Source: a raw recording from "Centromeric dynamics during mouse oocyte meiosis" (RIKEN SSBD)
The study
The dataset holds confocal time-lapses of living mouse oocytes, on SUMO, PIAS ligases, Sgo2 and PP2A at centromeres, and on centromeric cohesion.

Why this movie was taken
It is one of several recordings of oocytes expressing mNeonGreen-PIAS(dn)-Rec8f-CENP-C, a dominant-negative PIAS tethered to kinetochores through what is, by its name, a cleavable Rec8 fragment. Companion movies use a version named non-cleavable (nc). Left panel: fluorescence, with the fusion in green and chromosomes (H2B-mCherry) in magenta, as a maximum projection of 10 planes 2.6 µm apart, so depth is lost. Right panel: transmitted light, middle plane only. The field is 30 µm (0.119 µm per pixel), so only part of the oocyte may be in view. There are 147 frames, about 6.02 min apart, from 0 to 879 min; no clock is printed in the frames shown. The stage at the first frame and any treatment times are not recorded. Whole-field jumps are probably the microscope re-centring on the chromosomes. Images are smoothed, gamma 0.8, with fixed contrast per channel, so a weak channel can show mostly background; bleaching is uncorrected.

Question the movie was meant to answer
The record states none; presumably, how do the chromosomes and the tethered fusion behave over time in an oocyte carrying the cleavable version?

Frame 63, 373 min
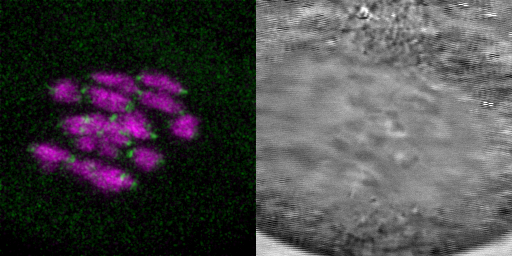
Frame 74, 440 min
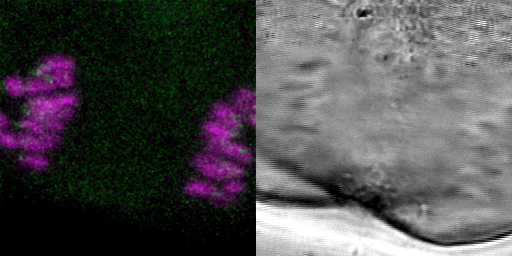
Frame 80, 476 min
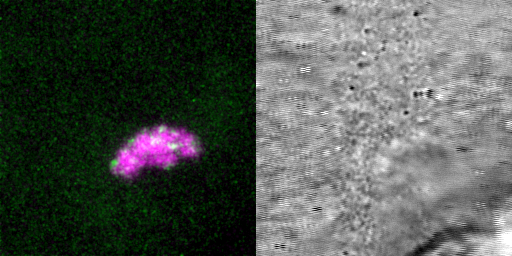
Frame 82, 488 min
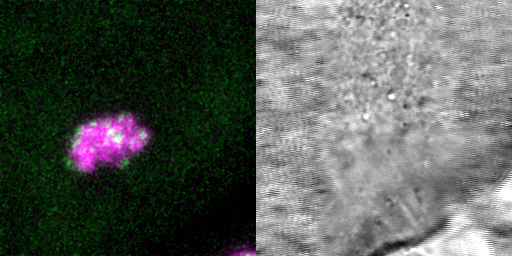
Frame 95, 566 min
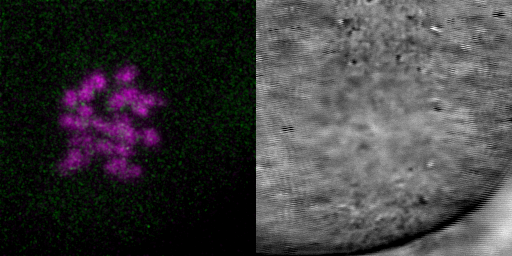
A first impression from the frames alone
The PIAS fusion coats all the retained chromatin between the divisions, then leaves the arms. Frames: the fusion is weak on the segregating sets at 440 min, then forms patchy foci and a strong coat over the whole compact mass at 464-506 min. The coat is lost as the chromosomes scatter by about 530 min. Loss followed by gain cannot be bleaching alone. Known: separase and the fall in CDK1 activity act around this time, and mouse oocytes do not form a nucleus here. Inference: a cytoplasmic pool binds chromatin when CDK1 activity is low, perhaps through PIAS domains such as SAP or through SUMO interaction. PIAS inhibition would then return to the whole chromosome in the interval when the cleavable tether should have removed it. Crowding of chromosomes in projection adds to the apparent coat.

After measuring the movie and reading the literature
PIAS fusion briefly floods chromosomes between meiotic divisions
In 5 of 5 mouse oocytes whose chromosomes could be followed, a SUMO-ligase fragment meant to sit at kinetochores rose about 1.5- to 2.5-fold relative to chromatin after the first meiotic division and then fell again as the chromosomes scattered, whether or not its tether was of the cuttable kind; why it does so is untested.

Untested first: nothing here shows why the fusion moves, which part of it binds, or whether it inhibits anything there. No PIAS-free construct, kinase test or raw stack was available.

What is seen is solid. After anaphase I, mouse oocyte chromosomes draw together briefly before scattering for meiosis II. In this oocyte the kinetochore-tethered PIAS fusion, faded by late meiosis I, brightens in that pause and then goes. Fusion per H2B climbs from 0.163 to 0.351 and falls to 0.083; projected fusion on the retained set doubles in seven frames and loses two thirds in the next five while H2B stays nearly level. The same rise and fall occurs in 5 of 5 oocytes that can be followed, three cleavable and two non-cleavable, by 1.5- to 2.5-fold. A sixth left the field. Tether cleavability is therefore not required.

The pattern is a diffuse coat plus brighter foci. All six coat frames tested, from two oocytes, were smoother than randomly scattered kinetochore spots, yet much patchier than H2B.

Could the projection have made it? Planes 2.6 µm apart and maximum projection lose overlap and depth, and crowding strengthens the look. Later compact plates show no such rise, so crowding alone fails. Against my reading, H2B is saturated in up to 14% of pixels and local green background doubles at the peak; these may inflate the size, but hardly create a transient doubling of background-subtracted fusion. Depth effects are not excluded.

A peak in early prometaphase I appears in 6 of 6 movies, with arms of separate chromosomes labelled by eye in this one. Bleaching confounds its later fall. Cdk1 activity rises gradually then (PMC5457479) and is proposed to recede partly between divisions (PMC12436617). I therefore infer, at about 55%, a chromatin affinity that M-phase kinase activity lowers. The absence of label in the intact nucleus counts against it unless import fails. Polar-body chromatin reads higher than oocyte chromosomes in 10 of 12 measurements, in one oocyte, with two against: suggestive only. PIAS-specific recruitment to SUMO-modified chromatin is the main rival.

The nearest paper that I opened, PMC5457479, shows Sgol2 leaving arms for centromeres in early meiosis I; the reloading of a PIAS fusion between divisions is what remains as new. The likely source, Ding et al. 2018, studies this window and could not be read, so it may already mention the coat. The first reader's 'PIAS inhibition returns to the whole chromosome' is supported for localisation of the fusion only.

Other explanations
1. PIAS-specific recruitment to SUMO-modified chromatin in late anaphase/telophase I (about 25%). For: PIAS and SUMO are needed for cohesion after anaphase I (Ding 2018 as cited in PMC12436617). Untested: no PIAS-free or domain-mutant construct.
2. CENP-C or kinetochore reloading blurred over a tight mass (about 12% as the whole account). For: foci rise too (index 2.5 to 8). Against: 6 of 6 frames smoother than simulated spots, but with random placement, 2 oocytes only; pole-clustered spots were not simulated.
3. Optical or projection effects (depth, focus, H2B saturation, crowding; about 8% as the whole account). Later compact plates without coat, and the rise in fusion at near-level H2B, argue against; not excluded voxel by voxel.
4. New translation alone (under 5%): cannot give the two-thirds loss in 30 min.
5. Bleaching alone: rejected, since gain precedes loss.
(Rivals 1 and 2 may combine with the best explanation.)

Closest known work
Nearest opened: PMC5457479 (passages). GFP-Sgol2 lies along bivalent arms after GVBD and moves to centromeres as Cdk1 rises gradually, in live mouse oocytes. Same: arm label in early MI giving way to centromeres. Differs: another protein, Aurora B/C dependence, and no interkinesis coat in the passages read. Left as new: the transient reloading of a PIAS(dn) fusion between divisions in both tether versions.
Others:
PMC12436617 (passages opened): cites Ding 2018; says cyclin B1-Cdk1 is proposed to recede only partially between divisions; no PIAS imaging in the passages read.
PMC8370769 (passages opened): PP2A-B55 at MI/MII in sea star; INCENP relocates; other protein and species.
PMC4268692 (passages opened): C. elegans mitosis; chromatin SUMO falls in anaphase, SUMO in daughter nuclei by telophase.
PMC11496499 (passages opened): SUMO-2/3 on mouse oocyte chromatin after GVBD and in MI, by staining; no interkinesis series in the passages read.
PMC8629431 (passages opened): Rec8 and protection across MI-MII; no PIAS in the passages read.
Ding 2018: not opened, the most likely place for prior mention.

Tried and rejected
Rejected as sole cause: bleaching (gain then loss), crowding (later compact plates), random foci blur (6 of 6 frames). Weighed but not excluded: H2B saturation up to 14%, local green background doubling, depth change, projection undersampling. Not compared: coat size between tether versions, because expression and contrast differ by movie. Weakened: the polar-body comparison (10 of 12 for, 2 against, one oocyte). Could not be run: PIAS-free control, kinase test, per-voxel ratio, the remaining foci simulations. Two listed movies were not opened (limit).

